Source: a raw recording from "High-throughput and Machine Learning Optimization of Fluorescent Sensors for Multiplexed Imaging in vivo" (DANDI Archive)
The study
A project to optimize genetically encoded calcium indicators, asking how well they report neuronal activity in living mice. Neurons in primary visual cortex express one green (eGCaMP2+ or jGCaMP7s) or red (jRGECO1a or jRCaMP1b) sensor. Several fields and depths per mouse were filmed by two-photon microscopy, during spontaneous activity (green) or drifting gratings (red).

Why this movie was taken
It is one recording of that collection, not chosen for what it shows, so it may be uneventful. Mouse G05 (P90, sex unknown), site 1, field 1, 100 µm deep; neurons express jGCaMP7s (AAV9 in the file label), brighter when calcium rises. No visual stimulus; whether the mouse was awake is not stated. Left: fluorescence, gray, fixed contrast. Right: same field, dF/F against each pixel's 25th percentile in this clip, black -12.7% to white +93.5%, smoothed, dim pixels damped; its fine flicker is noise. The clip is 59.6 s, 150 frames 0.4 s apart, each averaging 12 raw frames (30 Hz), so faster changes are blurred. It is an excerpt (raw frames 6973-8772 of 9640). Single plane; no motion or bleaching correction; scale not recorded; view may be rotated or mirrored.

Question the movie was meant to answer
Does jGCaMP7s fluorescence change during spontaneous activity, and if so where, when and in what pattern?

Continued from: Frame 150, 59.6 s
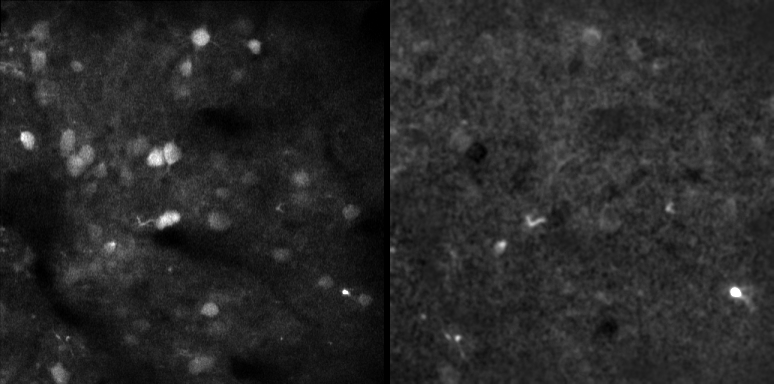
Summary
In these superficial visual cortex neurons, spikes and synaptic input open calcium channels; calcium-bound jGCaMP7s brightens until pumps and buffers clear the calcium. Without a stimulus, the network worked on two scales. Neuropil calcium rose across the whole field in repeated volleys, peaking near 1.2, 7.2, 11.6, 14.8, 18.0, 20.8, 22.4, 25.6, 31.2, 42.4, 50.8, 56.0 and 58.0 s, probably from synchronous input. The strongest, at 18.0 s, reached about 44%. Many faded within one to two seconds; lulls intervened, notably at 28.0–29.6, 38.4–39.6 and 48.0 s, and from 33 to 41 s only weak rises below 10% occurred.

A changing minority of somata joined, often late and outlasting the haze as cytoplasmic rings, probably after spiking. Recruitment was widest around 22–26 s. The soma near the top was low at 16.8 s, active around 18–19.6 s, low again at about 31–41 s, and active from about 43 s. Neurites, or possibly glial processes, often flared on their own schedule. Somata stay in register sideways, but focus shifts may contribute to some local changes.

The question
Yes: jGCaMP7s fluorescence changes during spontaneous activity, as field-wide neuropil volleys at irregular intervals of about 2 to 11 s, closest together between 11 and 26 s, plus sparse, staggered signals in somata and processes. Frames at 0.8–1.2, 17.6–18.0 and 42.0–44.0 s show the volleys; 26.4 and 48.0 s show somata outlasting them; 59.6 s shows isolated processes.

The movie answers whether, where and when clearly, but pattern only partly. Averaging to 0.4 s hides spread and spike timing, the animal's state is unknown, and drift is uncorrected. Somata that stay dark while the surrounding haze rises argue against laser fluctuation alone. Without electrical recording, fluorescence cannot be converted into spike counts.

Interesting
First, the volleys recur without a fixed period, some preceded by a weaker rise (49.6, 53.2–53.6 s). They could be up states or arousal fluctuations; in other work, neuropil calcium tracks field-potential up states under anaesthesia [PMC9950142]. I am confident of the recurrence, not of the cause. Simultaneous local field potential, pupil and running records, with full-rate imaging, would test this.

Second, compact processes activate apart from the haze: the winding process is active around 16–19 s and again at 56.4–59.6 s, a spot left of the central vessel is raised at both 0.0 and 59.6 s, and two separate curved filaments flare, one in the first volley and another at 31.2 and 41.6 s. These may be dendrites or axons with local calcium entry. Independence is moderately certain, identity is not. Volume imaging of sparsely labelled cells with a calcium-insensitive red marker would trace them and control for focus.

Third, the body beside the left vessel, with its arbor, climbs from about 7.2 s, stays strongly active through several volleys and fades gradually until about 34 s. That suggests prolonged firing or a perivascular astrocyte; in other work astrocytes show whole-cell calcium rises lasting several seconds [PMC5524333]. Identity is uncertain. An astrocyte marker, or targeted patch recording, would decide.

